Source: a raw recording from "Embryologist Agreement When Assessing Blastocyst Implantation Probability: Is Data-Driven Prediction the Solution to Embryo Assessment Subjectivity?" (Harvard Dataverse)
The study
Embryologists and a model graded these videos for implantation probability, and three embryologists gave Gardner scores. There are no treatment or control groups. This embryo's grades and outcome are not given.

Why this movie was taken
The collection was made to compare assessments of embryos; this recording was not chosen for any particular event and may be uneventful. It shows one living human IVF embryo in a round culture microwell of a time-lapse incubator (EmbryoScope-type, inferred). Grey is label-free transmitted light at one focal plane, so there are no fluorescent markers and parts out of focus are unclear. The large ring is the well wall. There are 355 frames, about 20 min apart, from 0.6 h to 118.5 h on the instrument's clock (zero inferred to be insemination); frame 100 = 33.5 h, frame 200 = 66.8 h, frame 300 = 100.2 h. Spacing is slightly uneven. No stimulus or treatment is recorded; insemination method, culture conditions and pixel size are unknown. The compressed source was shrunk to 360 px, given one fixed contrast, had its corner labels blanked and was not registered. Abrupt whole-field changes of position, focus or brightness are probably from the instrument or dish handling.

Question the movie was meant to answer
What visible changes does this embryo undergo during culture, and when, that an assessor could use to grade it?

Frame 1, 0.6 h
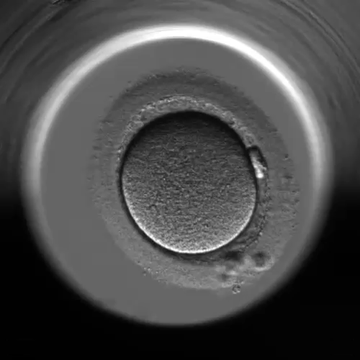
This is a single human egg at the very start of development, still one cell about half an hour after presumed insemination. Its large, finely granular cytoplasm holds the maternal RNAs, proteins and mitochondria that must drive the first divisions, before the embryo's own genome takes over, in human embryos mainly around the four- to eight-cell stage. Around it lies the zona pellucida, a thick glycoprotein coat that binds sperm and later holds the blastomeres together. Granular material lines the narrow space beneath the coat, and a few probable cumulus or corona cells cling outside. The egg is otherwise almost bare, which would fit ICSI, though the method is not recorded.

A small, flattened body pressed against the egg is most likely the first polar body, showing that meiosis I is complete. No second polar body or pronuclei can be seen, so the egg is probably still at metaphase II or only just activated; fertilization itself cannot be confirmed in this focal plane.

If sperm entry has triggered calcium oscillations, meiosis should finish and two pronuclei form within hours. The recording then tests whether, when and how evenly the embryo cleaves, compacts and forms a blastocyst, the features assessors grade.

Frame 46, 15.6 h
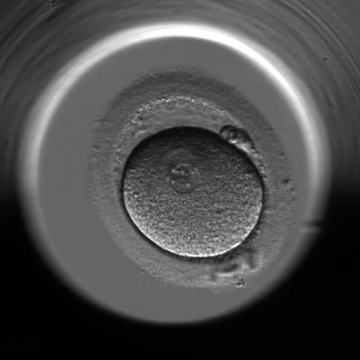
The egg has activated, finished meiosis and become a zygote-stage cell. Between 1.6 and 1.9 h a second small body appears beside the first polar body, most likely the second polar body, which carries away one set of maternal chromatids. This supports the earlier reading of an egg at metaphase II. It is early: in a series of ICSI zygotes, extrusion came on average 3.6–4.0 h after time-lapse culture began [PMC11989818], so this egg may have been activated somewhat before clock zero.

A nuclear envelope then assembles around decondensing chromatin: a pronucleus is faint at 10.6 h, clear by 11.6 h and slightly larger at 15.6 h. It holds several small bodies, probably nucleolar precursors, and DNA replication is probably under way inside. A fainter curved outline touching it on the side nearer the polar bodies is probably the second pronucleus, out of focus. If so, fertilization was normal (two pronuclei), but one plane cannot prove it or reveal parental origin.

Between 5.6 and 7.9 h the cell also flattens and draws away from part of the zona, widening the perivitelline space there, probably through cortical actomyosin remodelling. It has not yet cleaved.

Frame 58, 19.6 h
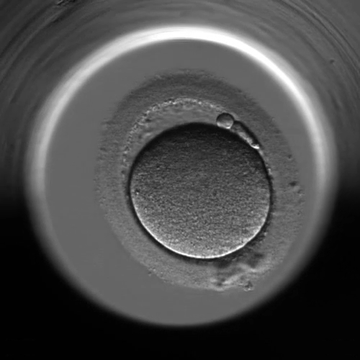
The zygote has left interphase and entered its first mitosis. Its pronuclear envelopes break down within one 20-minute interval, 18.3–18.6 h: the clear pronucleus and the fainter curved outline beside it both vanish, leaving evenly granular cytoplasm. CDK1-cyclin B probably drives this by disassembling the lamina and nuclear pores, freeing condensed chromosomes for the spindle. A focus shift is less likely, since the cell edge and polar bodies stay visible and neither outline returns by 19.6 h. Their joint loss fits two synchronized pronuclei, though the second remains unproven.

Until then the pronucleus persisted while its nucleolar precursors rearranged, gathering into a tighter group by 17.6–18.3 h. This probably reflects chromatin reorganizing before mitosis.

The cell also becomes rounder, consistent with rising cortical tension at mitotic entry. Beside it, one probable polar body now looks like a distinct sphere and the other lies flattened under the zona, perhaps displaced by the rounding. Pronuclear fading is early: one large clinical series averages about 25 h [PMC13057345]. Either this embryo is fast or zero lags its activation, as the early second polar body also suggested. No cleavage furrow is visible yet.

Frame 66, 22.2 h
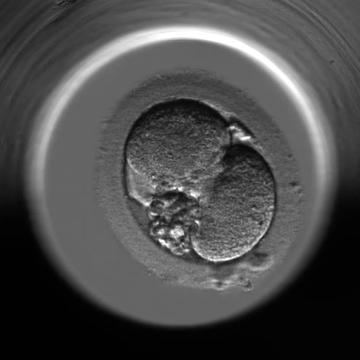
The zygote completes its first cleavage and sheds cytoplasmic fragments as it divides. It stays round and unchanged to 20.6 h, probably while the spindle aligns its chromosomes. It then flattens and dips inward on the polar-body side by 20.9 h, and by 21.2 h a furrow cuts in there while the opposite surface becomes ragged. Two blastomeres are apparent by 21.6 h, so the change from a sphere takes about an hour. Anaphase spindle signals probably activate RhoA, and an actomyosin ring then pinches the cell.

A cluster of fragments appears where the ragged cortex was, and lies in the cleft at 22.2 h. It probably formed by unstable cortical blebbing around the furrow; whether any fragment holds chromosomes cannot be seen. The blastomeres look similar in size, and they round up and shift against each other, one now filling the former perivitelline gap. No nuclei are evident yet.

Division follows pronuclear fading by about 3 h, a usual interval (mean 2.6–3.1 h in ICSI zygotes [PMC11989818]), but is early on this clock. The early start therefore lies before mitosis rather than in a shortened division. Assessors would weigh the even cells against the fragmentation.

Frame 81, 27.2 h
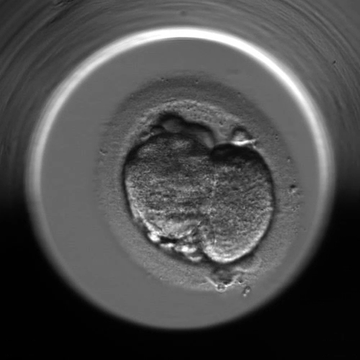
One blastomere's cortex remains unstable after cleavage, and its cytoplasm surges from place to place while its sister stays smooth and nearly still. By 23.2 h the active cell has narrowed to a neck reaching toward the fragments, and by 24.6 h most of its contents fill that side, leaving a pale, organelle-poor lobe under the zona. Granular cytoplasm occupies this lobe by 25.6 h, and by 27.2 h it has shrunk to a collapsed remnant above one broad cell. Probably actomyosin contraction drives cytoplasm into weakly anchored cortex as a giant bleb, which then retracts.

A round nucleus with a nucleolus-like body, clearest at 24.6 h, indicates interphase, so the lobe that briefly resembles a third cell is probably not a daughter. Movement out of focus could contribute to its disappearance.

The fragments become a thin rim under the zona, compressed, covered or partly reabsorbed; one plane cannot tell. An assessor sampling at 25.6 h might misread this two-cell embryo as three-cell.

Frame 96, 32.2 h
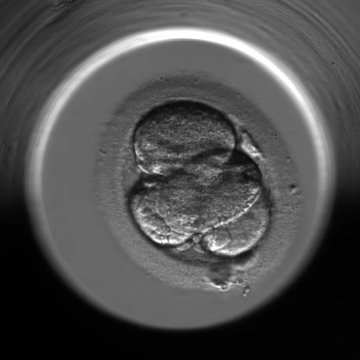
The two-cell embryo finishes its interphase and goes through its second round of cleavage. The former lobe shrinks to a few small spheres under the zona by 27.9–28.9 h, and the active blastomere then rounds up into the space it left, supporting the view that it was a bleb, not a daughter. Giant blebs can thus leave fragments behind. The quieter cell shows an oval nucleus at 27.9–28.9 h that is gone by 29.9 h, and a fainter, probably nuclear, clearing in its sister at 29.9 h is lost by 30.6 h. Both cells become rounder, as expected when cortical tension rises in mitosis, and fragments re-emerge in the cleft, so they were not all reabsorbed.

Two whole outlines are still present at 31.6 h; by 31.9 h they have broken up, and at 32.2 h the cells form an overlapping cluster. At least three profiles, and probably four, are visible, which would mean near-synchronous division, but overlap hides which are sisters and whether the paler lower profiles are cells or large fragments. About 10 h after first cleavage, this timing fits a full cell cycle with DNA replication rather than premature direct cleavage.

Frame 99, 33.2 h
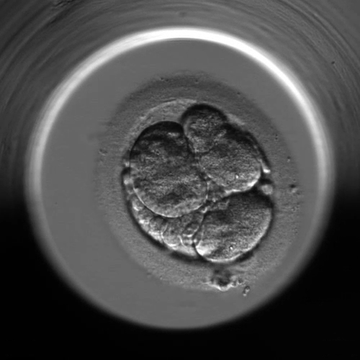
The embryo now has at least three cells, and its upper blastomere pushes out a lobe that could be a further cell. The overlapping central cell slides to one side by 32.9 h, probably as rounding and shifting adhesion repack the cells within the zona. The paler profile near the outer debris fills with granular cytoplasm and proves to be a full-sized blastomere, perhaps the central cell's sister. The opposite pale profile is packed with fragments, yet keeps a smooth outer edge. It may be a bed of fragments alone, or a fourth blastomere beneath them, so the count stands at three clear cells and one doubtful.

The upper blastomere changes fastest: it shifts toward the polar-body side and pushes out an organelle-poor lobe at 32.9 h, and by 33.2 h a smaller granular lobe is marked off by an indentation. This could be delayed, unequal cytokinesis or another giant bleb like the one at 25.6 h. No nucleus is visible to decide. Persistence and a nucleus would favour a daughter. Assessors would note the uneven sizes and substantial fragmentation.

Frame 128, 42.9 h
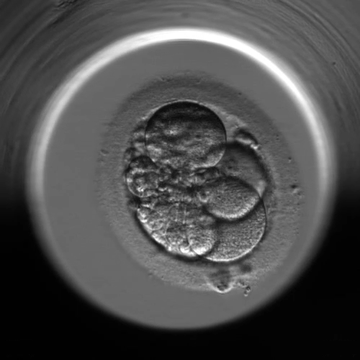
The embryo goes from cortical turmoil to a quiet interphase, with three large blastomeres clear and a heavy load of fragments. The lobe that might have been a further cell shrinks to a small sphere by 34.2–34.6 h, so it was probably another giant bleb; its parent becomes the smooth, out-of-focus blastomere. A second blastomere, the former central cell, is active too: by 33.9 h it is drawn into a dumbbell, one rounded part under the zona and one at the embryo's centre. By 34.6 h the outer part has swelled again as the central one dwindles. Smaller lobes come and go beside it at 34.9 and 36.6 h, and from 37.9 h it has a single broad outline. Cytoplasmic surging or reversed cytokinesis would explain this, so unstable cortex is not confined to one cell.

The two smoother blastomeres now overlap; the lens-shaped area between them is probably that overlap, not an extra cell. The compartment opposite is filled with fragments but has a smooth, cell-sized edge. The three clear cells would hold only roughly two-thirds of the zygote's volume if spherical, so it may contain a fourth blastomere as well as fragments.

From 39.6 to 42.9 h the arrangement barely changes. A smooth central area in the mottled upper cell at 39.2–41.2 h may be a nucleus. Uneven cells and extensive fragmentation would lower a cleavage-stage grade, despite the early first division.

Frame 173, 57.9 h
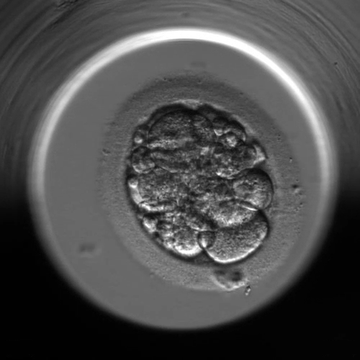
The embryo leaves its quiet interphase and enters another round of cleavage, with its blastomeres dividing out of step. The out-of-focus smooth blastomere is whole at 44.2 h, breaks up at 44.6 h, and by 45.2 h has given way to a smaller cell beside the polar-body side and paler cytoplasm more centrally. The large upper blastomere is still whole at 45.6 h, but from 45.9 to 46.6 h a big and a small rounded profile replace it, suggesting unequal cleavage. The blastomere nearest the outer debris shrinks in outline by roughly a fifth between 45.6 and 51 h and shows a stacked profile above it; division is likely, though overlap with a neighbour contributes. Coming about 13 h after the second round, this fits a full cell cycle.

Cortical instability returns with mitosis: a pale, organelle-poor dome swells under the zona on the polar-body side at 46.2–47.2 h and is gone by 47.6 h. The granular smaller compartments, by contrast, are not absorbed back. Probably six or more cells exist, but overlap, fragments and the lack of clear nuclei prevent an exact count.

From 52.9 to 57.9 h change slows, and cells press together along flatter borders. Crowding within the zona or early E-cadherin adhesion could explain this; outlines remain distinct, so it is not compaction. Uneven cells and persistent fragments still weigh against a high grade.

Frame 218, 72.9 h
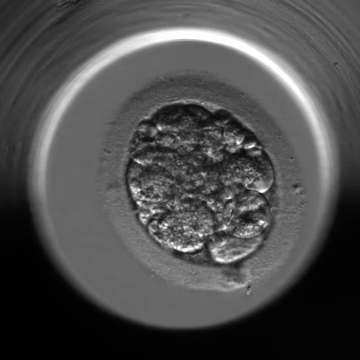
The embryo holds a long interphase, and then the cells nearest the outer debris abruptly divide or bleb. From 57.9 to 69.9 h the large smooth blastomere and the profile stacked on it keep their shapes, while cells and fragments elsewhere shift only slightly. Human transcription is known to be under way by the eight-cell stage [PMC8826644], so this pause may accompany that handover, though transcription cannot be seen here, and slow or checkpoint-delayed cycles in a damaged embryo would look the same.

The pause ends within about 40 minutes: the smooth blastomere is intact at 69.9 h, distorts at 70.2 h, and by 70.5 h several smaller lobes, one pale and organelle-poor, replace it while granular cytoplasm bulges centrally. By 72.9 h these have repacked into a broad granular cell with a pale cap, a mottled rounded profile and a pale, organelle-poor compartment. Cleavage is likely, but given this embryo's history some lobes are probably blebs or fragments; without visible nuclei, no count is secure.

Central borders become harder to trace, perhaps from early adhesion or simply overlap. Peripheral cells still bulge separately, so compaction is not established at about day 3.

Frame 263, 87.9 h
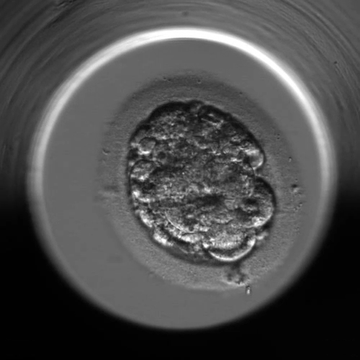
The embryo first cleaves into smaller cells, then compacts, pulling most of its blastomeres into a shared mass while leaving much of its fragmented material outside. At 75.2–77.9 h more, smaller compartments appear, and a distinct granular cell stands out on the side away from the outer debris, though some may be blebs or newly in focus. From 80.5 to 85.2 h central borders fade steadily into continuous granular cytoplasm, while small spheres become beaded along the rim.

This sustained change favours true compaction over the mere overlap I considered at 72.9 h. In other work, human compaction depends mainly on actomyosin tension at cells' outer surfaces, with cadherins holding contacts; fragments and poorly contractile cells would tend to be left out.

By 87.9 h compaction is still partial: rounded bodies bulge near the debris, whether cells or large fragments. The dark central slit could be a cleft; no blastocoel is established. Assessors would note compaction at a fairly ordinary time, but with substantial exclusion.

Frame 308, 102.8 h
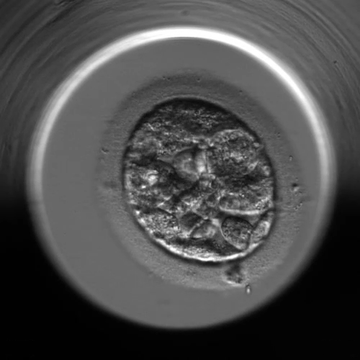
The embryo finishes compacting and probably begins cavitating, moving from morula to early blastocyst. Rounded bodies still bulge near the debris at 90.5 h, but by 92.9 h most cells form one granular mass inside a beaded rim, with a few curved outlines left near the debris. The central slit seen at 87.9 h does not persist, so it was probably a transient cleft rather than an early blastocoel.

The mass fills the zona from about 95 h, but beads stay visible along the rim until about 98 h and only then become hard to see, either flattened, covered or taken in. Fine curved borders and pale areas appear inside by 97.2–97.9 h, then an angular pocket at 99.2–100.5 h. The pocket is almost lost at 101.2 h, reopens at 101.5 h, and several are present by 102.8 h. Their angular shape favours fluid between cells over round vacuoles, and the closing and reopening suggest gaps not yet held open by a good seal, though focus could contribute. Outer cells probably seal with tight junctions and pump sodium inward, drawing water; in mouse embryos, pressure opens many small gaps that later merge [PMC10656516].

No single cavity or inner cell mass is distinguishable, and the zona is not clearly thinner. The rounded granular body beside a pocket near the debris may be a cell or an enclosed fragment. Blastulation starts at a fairly ordinary time despite heavy fragmentation.

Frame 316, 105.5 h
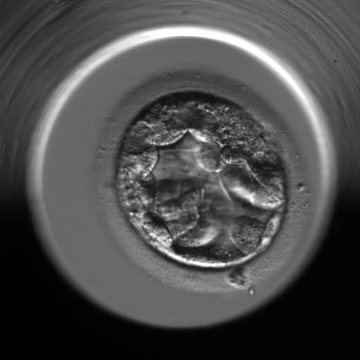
The embryo is now clearly cavitating: its separate fluid pockets enlarge and join into a broad, still partitioned blastocoel. The pockets open gradually from 103.2 h, and by 104.2–104.5 h the cells between them are stretched into thin bridges meeting near the centre. By 105.5 h some of these bridges have been lost or drawn aside, and the surrounding cells bow into a large, scalloped space. This supports the earlier reading of fluid between cells. Continued ion and water transport probably raises pressure, parting weak contacts while stronger junctions hold as bridges.

The embryo also swells by about a tenth in diameter and its zona looks narrower, so the outer layer must seal well enough to hold pressure.

Granular cells thicken the wall opposite the debris, and a cluster projects into the cavity, but neither can yet be called the inner cell mass. The rounded body near the debris persists with a fainter border, as a cell or fragment. Assessors would see an early-expanding blastocyst whose lineages cannot yet be graded.

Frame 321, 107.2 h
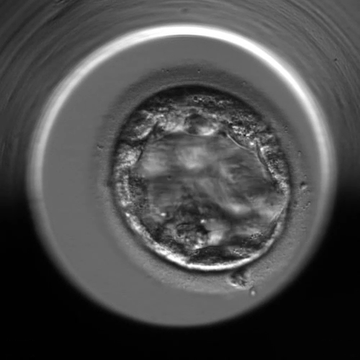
The blastocoel becomes one broad cavity in this plane as the last partitions give way and the embryo swells a further 4–5% in diameter. The pale rounded cell or lobe hanging into the cavity from the wall opposite the debris draws back from 106.2 h and is flattened against that wall by 106.8 h. The oblique bridge beside it fades over the same period, having either retracted or left focus. By 107.2 h the scalloped lining has become a smoother, thinner wall, as expected if pressure from continued ion and water transport stretches trophectoderm cells held together by junctions.

The rounded body near the debris also spreads into the wall, which favours a cell over a loose fragment. The granular cluster meanwhile gathers into a compact mound on the debris side. It is now the better inner cell mass candidate, since the opposite wall has thinned, but it is blurred and could include fragments. Assessors would see a more expanded blastocyst, with lineage grading still tentative.

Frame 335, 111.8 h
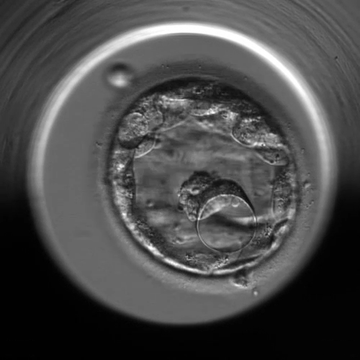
The blastocyst pauses and then resumes expanding, ending about 5–6% wider, while part of the mound inside its cavity inflates into a clear vesicle. Its outline is 2–3% narrower at 108.2 h than at 107.2 h and regains that width by about 110 h, perhaps a slight loss of fluid or a focus change. The mound bulges inward from the debris-side wall and shifts sideways by 110.2 h. A rounded, paler part appears beside its granular lump from 110.5 h, and by 111.8 h this is a thin-walled sphere nearly a third of the embryo's width, with granular material pushed into a crescent. This is probably a cell with a giant vacuole, or inner cells sealed around a fluid pocket; a bleb from a damaged cell is also possible. This weakens my reading of the whole mound as inner cell mass; only the granular lump remains a candidate.

Wall cells opposite the debris round into the cavity by 111.2 h, from mitotic rounding, swelling or local relaxation. At 109.2 h a blurred sphere appears near the zona's outer edge within one 20-minute interval, and its image roughly doubles in area by 111.8 h. It may be trophectoderm herniating through a small opening, though no connection is visible and focus could exaggerate its growth.

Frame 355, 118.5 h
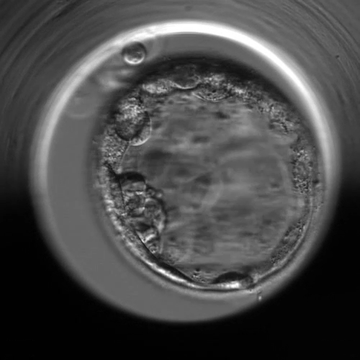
The blastocyst keeps expanding, widening by about 15% to fill a stretched, much thinner zona. This is steady rather than sudden: about 2% an hour, slower than the first swelling at 102.8–107.2 h. Continued ion and water transport probably drives it, and the trophectoderm clearly holds pressure. Two neighbouring wall cells near the debris round up at 112.2–113.5 h and flatten by about 115 h, probably around mitosis. Most other inward-rounded cells also flatten, although one pair on the side away from the debris persists.

The granular lump parts from the vesicle by about 112.5 h and crosses the cavity, appears two-lobed at 113.8–115.2 h, reaches the side wall by 116.2 h and spreads there by 118.5 h as a mound of several cell-like compartments. Because that rounded wall pair barely moves, whole-embryo rotation is unlikely, so the lump was not firmly attached on the debris side. It may be a small, loosely tethered inner cell mass, or excluded or degenerating cells. A large blurred sphere, probably the vesicle, remains in the cavity out of focus and shifts from place to place until at least 117.9 h, so it seems to float free rather than burst at once.

A second blurred body appears outside by 113.5 h and others follow, strengthening the case for trophectoderm herniation or blebbing through a small zona opening, though no connection shows. Assessors would see an expanded blastocyst by day 5, with an uncertain inner cell mass.

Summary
A single human egg, working first from maternal stores, becomes a fluid-filled epithelium inside its zona. A probable second polar body appears at 1.6–1.9 h and one clear pronucleus by 11.6 h, with a probable second. Pronuclear breakdown at 18.3–18.6 h leads to cleavage at 21.2–21.6 h, with fragments shed from unstable cortex. Giant blebs mimic extra cells near 25.6 and 33–34 h. Three large blastomeres are clear by 42.9 h, with a possible fourth among the fragments, and probably six or more cells exist by 57.9 h. A long quiet period ends abruptly at 70.2–70.5 h and may accompany major genome activation.

From 80.5 h, contractility and adhesion probably draw the cells together; compaction is largely complete by 92.9–95.2 h, after much fragmented material was initially left outside. Fluid pockets appear at 97.9–102.8 h and merge into one broad cavity by 107.2 h, probably through ion and water transport across a sealed trophectoderm. By 118.5 h the expanded blastocyst has stretched and thinned its zona, with a wall-attached mound that may be inner cell mass.

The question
The movie answers this partly. The embryo's main milestones are clear: pronuclear fading (18.3–18.6 h), first cleavage (21.2–21.6 h), second-round division (31.6–32.2 h), compaction (from 80.5 h), cavitation (97.9–102.8 h) and expansion (102.8–118.5 h). The first steps run 6–7 h ahead of one large clinical series (fading about 25 h, two cells about 28.5 h [PMC13057345]), but compaction starts at an ordinary time (group means 80–88 h [PMC9883889]); the lead is lost over the long quiet period, and part of it could be a late clock zero. Fragmentation and uneven cells at 27.2–57.9 h would lower a cleavage-stage grade, whereas the 118.5 h frame shows substantial expansion, so the assessment depends on when it is made. Exact cell counts, two-pronuclear fertilization, inner cell mass quality and full hatching status remain unresolved in one focal plane. The trophectoderm holds pressure but looks uneven. Implantation potential cannot be judged from this recording, since grades and outcome are absent.

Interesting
First, giant blebs fill with cytoplasm and retract at 23.2–28.9 h in one cell of the two, and probably again at 32.9–37.9 h in at least two blastomeres, one of which is drawn into a dumbbell at 33.9 h. Weak cortical anchoring could cause both these and the fragments. I am fairly sure of the first bleb, but not of the cause. Live actin and membrane imaging in donated research embryos, with mild myosin inhibition, would test it.

Second, the granular lump parts from a large vesicle and crosses the cavity at 112–118.5 h while a rounded wall pair barely moves; the vesicle probably floats on, out of focus. The lump could be a loosely tethered inner cell mass or excluded cells; I am confident of the displacement in this plane, not of its identity. Focal stacks, then NANOG, GATA3 and cell-death staining, would distinguish them.

Third, spheres appear outside from 109.2 h, one sharply focused at 118.5 h. They may be trophectoderm or blebs escaping through a zona opening. Confidence is moderate to low, since no connection shows. Three-dimensional membrane and DNA imaging would reveal any breach, continuity or nuclei.

